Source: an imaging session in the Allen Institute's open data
# Inhibitory neurons in the visual cortex of a late-licking mouse: a fast signal for change, a slow trace of the picture

This mouse had partly learned what to do, but not how quickly to do it. It licked about half the time when a picture changed, yet seven in ten of its answers came too late to earn water. Meanwhile the inhibitory neurons of its primary visual cortex gave a brief collective burst at each change, whether or not an answer followed.

The surprise lay underneath that burst. Nearly every cell with a clear signal held a calcium level that depended on which picture was being shown, kept it through the blank intervals, and typically took seconds to let it go. During the first flash of a new picture, the population still mostly described the old one. This looks like the memory that the task requires. The evidence, however, points to something humbler: many of the cell bodies are slow, and they are slow about running as well as about pictures.

## The circuit and the experiment

Cortical inhibitory neurons form several families. Parvalbumin cells restrain the cell bodies of excitatory neurons, somatostatin cells restrain their dendrites, VIP cells mainly inhibit other inhibitory cells, and neurogliaform cells spread slow inhibition, especially in layer 1. Here the calcium indicator jGCaMP8s was targeted to all of them, so any family assignment below is a guess.

A seven-month-old male mouse was imaged for an hour in eight planes, 48 to 397 µm deep, from layer 1 to about layer 4. Each plane was 400 µm wide and was sampled about 9.5 times a second. Of 840 cell bodies, 507 lay clear of the image edge and had a usable signal of their own, and these generally brighter cells are the ones described. Activity is given in standard deviations (SD) of each cell's own lightly smoothed fluctuations. The glow of the surrounding inhibitory processes is fully subtracted, a strict choice, and I note where a gentler subtraction matters.

The mouse was at the first stage of training to use natural pictures. One of eight pictures flashed for a quarter of a second every 0.75 s, with grey in between. After ten or more flashes it changed, provided the mouse had held off licking for a few seconds, and a lick within about 0.7 s earned water. There were 261 changes, of which 42 earned water and 17 came with a free, half-sized drop. The mouse was free to run on a disc. No pupil or eye measurements were available, so running cannot be separated from arousal.

## Each picture has its own pattern of inhibitory activity

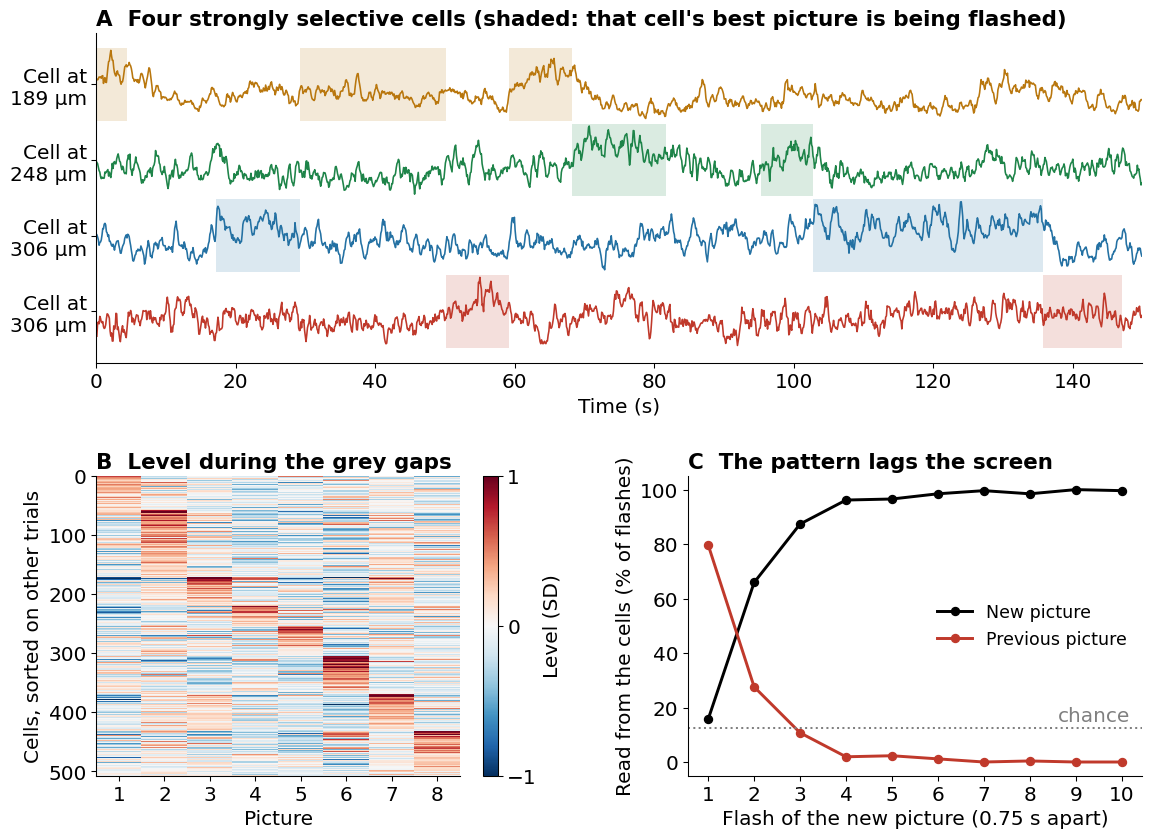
A repeated flash excited 331 of the cells (65%, or 92% with the gentler subtraction). The signal began to rise within about 70 ms and peaked near 0.3 s. But this ripple was small, 0.11 SD in the median cell. The difference in standing level between a cell's best and worst picture was 0.70 SD, even when measured in the grey gaps and on trials not used to choose those pictures. That is six times the ripple, or nearly three times with the gentler subtraction.

In 458 cells (90%) the level in the gaps depended on the picture, and in 97% once running and licking were allowed for. It was detectable in only about a third of the dim cells left out. After a picture had been repeated several times, a fifth of a second of activity during grey identified it on 98% of held-out trials, where chance is 12.5%.

The cells did not simply rise and fall together with the strength of each picture. Only 8% of the variation across pictures was common to the population (about a quarter before the shared glow was subtracted), and every picture was the favourite of at least 32 cells. A cell's preferences agreed with themselves across separate trials with a correlation of 0.91. They agreed with those of a neighbour within 60 µm at about 0.10, and with those of a cell more than 240 µm away at 0.08.

Inhibitory neurons are known to be broadly tuned for orientation, which is usually attributed to their pooling of many nearby excitatory cells. These results do not contradict that, because a reliable difference can sit on top of high activity for every picture. They do suggest that neighbouring inhibitory cells draw on different samples of input, so that each scene recruits its own mixture of them.

## The pattern lags the screen, probably because cell bodies are slow

On the first flash of a new picture, the population pattern was read as the previous picture 80% of the time and as the new one only 16% of the time (panel C above). The new picture won on 66% of second flashes, 87% of third flashes and 96% of fourth flashes. Even 4.5 s after the change, the old picture was the best match among the seven absent ones on 28% of trials, twice the chance rate.

New information was not late in arriving. The shift in the pattern on the first flash already pointed to the correct new picture on 62% of changes, against a chance rate of 14%. It was added to a large remnant of the past.

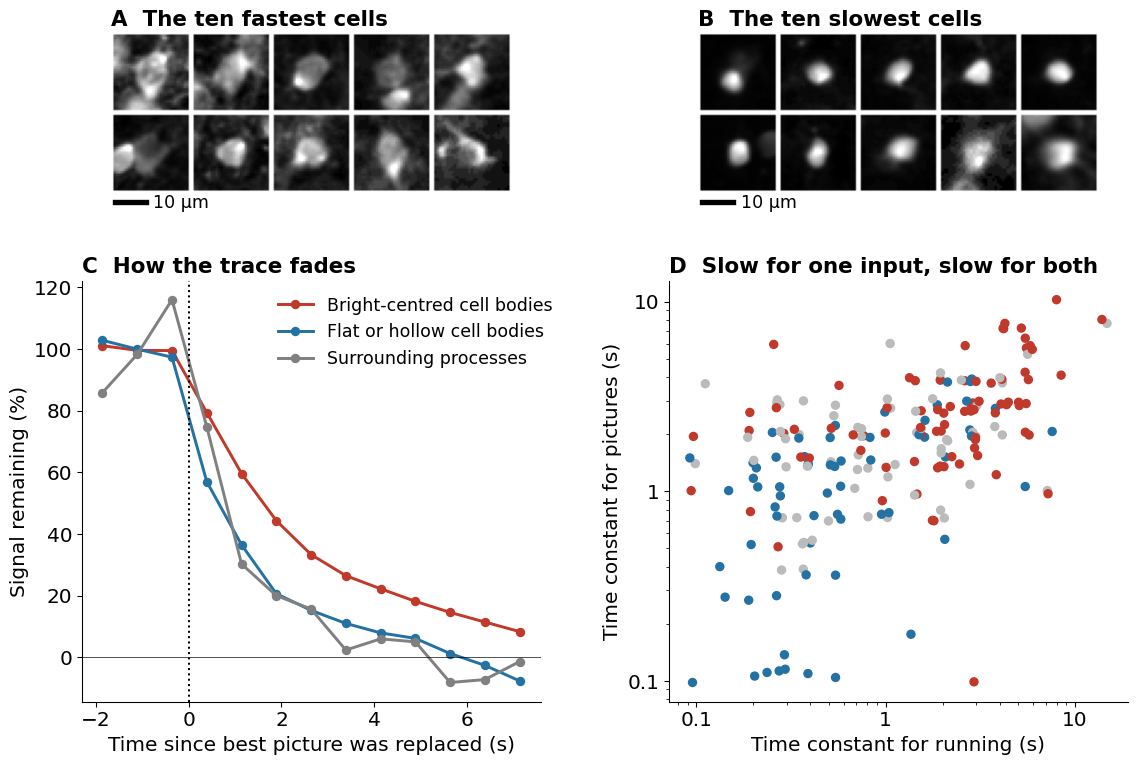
Three observations argue against calling this remnant a visual memory. First, a cell that was slow for pictures tended to be slow for running. Among 210 cells clearly affected by both, the median time constant was 2.0 s for pictures and between 1 and 2 s for running, with a roughly tenfold spread between cells. The two constants had a rank correlation of 0.54, and of nearly 0.5 when taken from separate parts of the session.

Second, a cell's appearance predicted its speed. In the third of cells with the brightest centres (red in the figure), both time constants were about 2.8 s. In the third that looked flat or hollow (blue), they were 1.0 s for pictures and 0.5 s for running. The bright-centred cells reported the old picture on 78% of first flashes, the flat or hollow ones on 38%. The relation was weaker but still present within single planes. Flat or hollow cells made up 57% of those at 248 and 306 µm, but at most 21% in any plane above.

Third, the surrounding inhibitory processes let go sooner than the bright-centred cells. About 2.6 s after a favourite picture was replaced, those cells kept 33% of their signal, while flat or hollow cells and the processes kept about 15% or less. The processes followed running with a time constant of 0.2 s or less.

In other work this indicator decays by half in about 0.2 s and stays mostly out of the nucleus, where calcium signals are slower (Zhang and colleagues, 2023). My best guess is that the bright-centred cells carry indicator in the nucleus, or enough of it to buffer their calcium, and so report a running average of their firing. Alternatively, small compact cells may belong to families that really do clear calcium slowly or keep firing. Only electrical recording could decide. The picture preferences are real in either case, but their persistence through the grey need not mean persistent inhibition.

## A change sets off a burst, whether or not the mouse answers

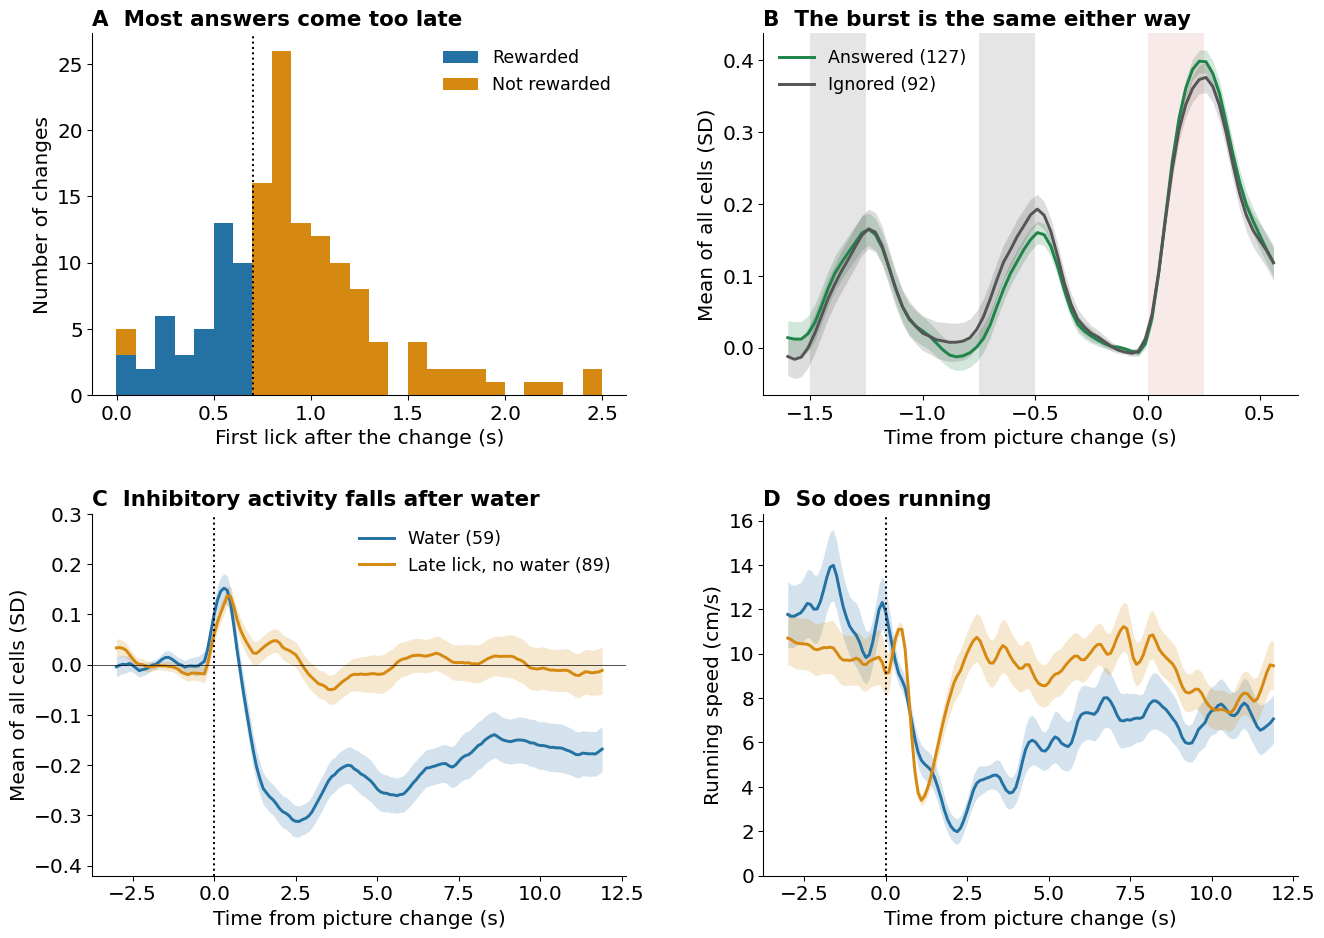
The mouse licked between 0.15 and 1.5 s after 127 of the 244 changes that brought no free water (52%). It did so after 21% of comparable flashes with no change. Its median delay was 0.84 s, and 89 of the 127 answers missed the deadline. Judged by rewards alone, it would have seemed to know almost nothing.

The first flash of a new picture drove the population 2.5 times as strongly as the preceding repeats. The increase was individually reliable in 169 cells (358 with the gentler subtraction), and virtually no cell showed a reliable decrease. It appeared at every depth, and also on the 12 changes during which the mouse stood still. It lasted for one flash only.

The burst measured 0.36 SD when the mouse answered and 0.34 SD on the 92 changes it ignored, meaning no lick for 3 s. The data allow answered bursts to be anywhere from about 8% smaller to 18% larger. Burst size did not predict the delay of the lick. Nor did it explain the animal's strong biases: the mouse answered 77% of changes to one picture and 16% of changes to another, yet the two gave bursts of 0.39 and 0.36 SD.

The likely mechanism is release from adaptation. Repetition weakens the excitatory pathways serving one picture, a new picture recruits fresh ones, and inhibitory cells inherit the surge. As far as these cells reveal, the mouse's failures arose after the change had registered in visual cortex. It even slowed after ignored changes, from 12 to 9 cm/s, so some were probably noticed.

## Water lowers inhibitory activity, partly by ending the run

The late licks provide a natural comparison, because the mouse saw a change, braked and licked, but got nothing. Between 1.5 and 6 s after such changes, population activity was exactly where it had been before. After water it was 0.26 SD lower, falling on 51 of 59 occasions, and it had not recovered ten seconds later (panel C above). Compared with late licks, water lowered 241 cells (48%) and raised 15.

About half of this followed from the change in running. After a fruitless lick the mouse was back at speed within about two seconds. After water its speed fell from 12 to 5 cm/s and recovered slowly. Yet trials matched for speed still differed by about 0.12 SD. The usual effects of running, licking and brain movement, measured at times away from water, left the same amount unexplained, and roughly a hundred cells were still reliably lower. The remainder was about 0.10 SD after earned water and 0.19 SD after the free drops, which may have been more surprising. It cannot be separated from drinking itself, since the mouse typically licked ten times for water and only twice in vain.

In an auditory task, reward activates most VIP cells across the cortex, including visual cortex (Szadai and colleagues, 2022). No such group stood out here. Fewer than 1% of cells rose reliably in the first second after water beyond what the picture and the animal's movements predicted, although a weak signal could have been missed. My guess is that water reached this circuit chiefly through a quieter state, which running speed only partly reflects.

## Running lifts four cells in five

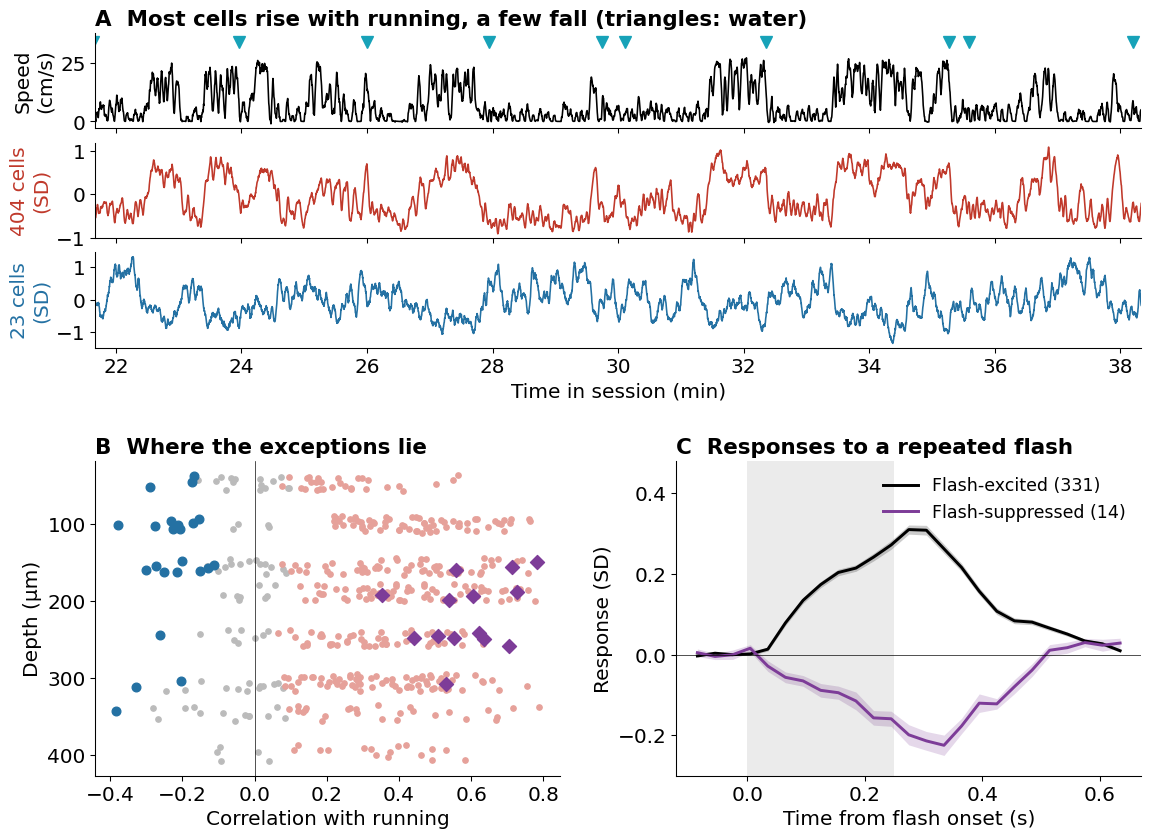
The mouse was restless. It was still for 30% of the hour, but never for as long as ten seconds, and it alternated stretches of fast running with stretches of short shuffles. Mean inhibitory activity tracked its recent speed with a correlation of 0.81. Under both forms of background subtraction, 404 cells (80%, red) rose with running and 23 (5%, blue) fell. Activity climbed with speed up to about 20 cm/s and then levelled off.

Running mainly raised the floor, although slow cell bodies would turn stronger visual responses into a higher floor too. From near stillness to fast running, the level between flashes rose by 0.66 SD, while the flash response grew from 0.11 to 0.17 SD and the differences between pictures grew by about 30%. The patterns kept their identity: those seen when the mouse was nearly still named the picture on 89% of running trials, and the reverse worked on 74%.

So broad a rise is hard to square with a simple scheme in which running excites VIP cells and they silence the other inhibitory cells. It agrees with the finding that VIP, somatostatin and parvalbumin cells all become more active during running when there is something to see (Pakan and colleagues, 2016). Acetylcholine and stronger local excitation are the probable drivers.

## Layer 1 cells follow running less, and many share a favourite picture

The one plane in layer 1 reversed the usual priorities. The picture explained more activity than running did in 36 of the 47 cells at 48 µm (77%), against 35% of deeper cells, mainly because running mattered less. Their median correlation with running was 0.15, compared with 0.29 in deeper cells of equal signal quality. Just below, at 101 µm, cells followed running as strongly as anywhere.

The cells that running suppressed were also mostly shallow. Nineteen of the 23 lay at 155 µm or above, where they made up 9% of cells, against 1% further down. The strict subtraction alone gave 45 such cells and a weaker bias towards the surface.

Unexpectedly, the two groups leaned towards the same picture, number 6 in the first figure. It was the favourite of 40% of layer 1 cells, against 12% of deeper cells, although picture 2 was about as popular in layer 1 when the mouse was nearly still. Picture 6 was also the favourite of 11 of the 23 running-suppressed cells, against 10% of running-excited cells. Only three cells belonged to both groups. The running-suppressed cells showed this bias whether the mouse was slow or fast, so speed does not explain it. The bias was not confined to the surface, however, since 15 of 40 cells at 346 µm shared it.

Molecular identification has shown that layer 1 VIP cells and some neurogliaform cells are among those less active during running (Bugeon and colleagues, 2022). They are candidates for the shallow group. My guess is that cells of one type share a source of visual input as well as a response to arousal. With only eight pictures, and the pattern noticed after the fact, this needs a second mouse.

## Only a few cells are suppressed by the flashes

Fourteen cells (3%, purple in the figure) dipped with each repeated flash, reached their lowest point near 0.3 s and recovered by 0.5 s. All lay between 155 and 306 µm, and all rose with running, with a median correlation of 0.58. In 13 of them the dip deepened during running, on average from 0.12 to 0.22 SD. The count depends on the treatment of the background, which brightens with each flash: 36 cells qualified under the strict subtraction alone, and only five of the 14 dipped with no subtraction at all.

This combination fits VIP cells, which are suppressed by familiar pictures in trained mice but driven by novel ones (Garrett and colleagues, 2020). It also fits the Sncg family, which is suppressed by visual stimuli and active during running (Bugeon and colleagues, 2022). Flash-driven inhibitory neighbours probably interrupt a steady drive from arousal. The rarity of such cells may mean that the pictures were not yet familiar, or simply that slow cell bodies smooth away a quarter-second dip.

## Apparent lick cells probably reflect movement of the brain

Around licks made away from any change or reward, 197 cells (39%) brightened or dimmed beyond what running predicted, including 61% of those below 300 µm. This could pass for a motor signal in the deeper layers. But cell bodies cut by the edge of the image dimmed at the same moments in several planes, which shows that the tissue shifted, starting about half a second before the tongue touched the spout.

A cell's apparent lick response was closely predicted by its sensitivity to such shifts at times far from any lick, with a correlation of 0.78 across cells. The mouse probably changes posture to reach the spout and carries cells slightly into or out of focus. The brightening outlasted the shift by about half a second, so part of it may be a true response to the movement, but this session gives no good evidence for inhibitory cells that encode licking. The shifts explained about 0.1% of a typical cell's variance beyond other factors, compared with 7% for running and 4% for the picture, so they do not account for the main patterns described here.

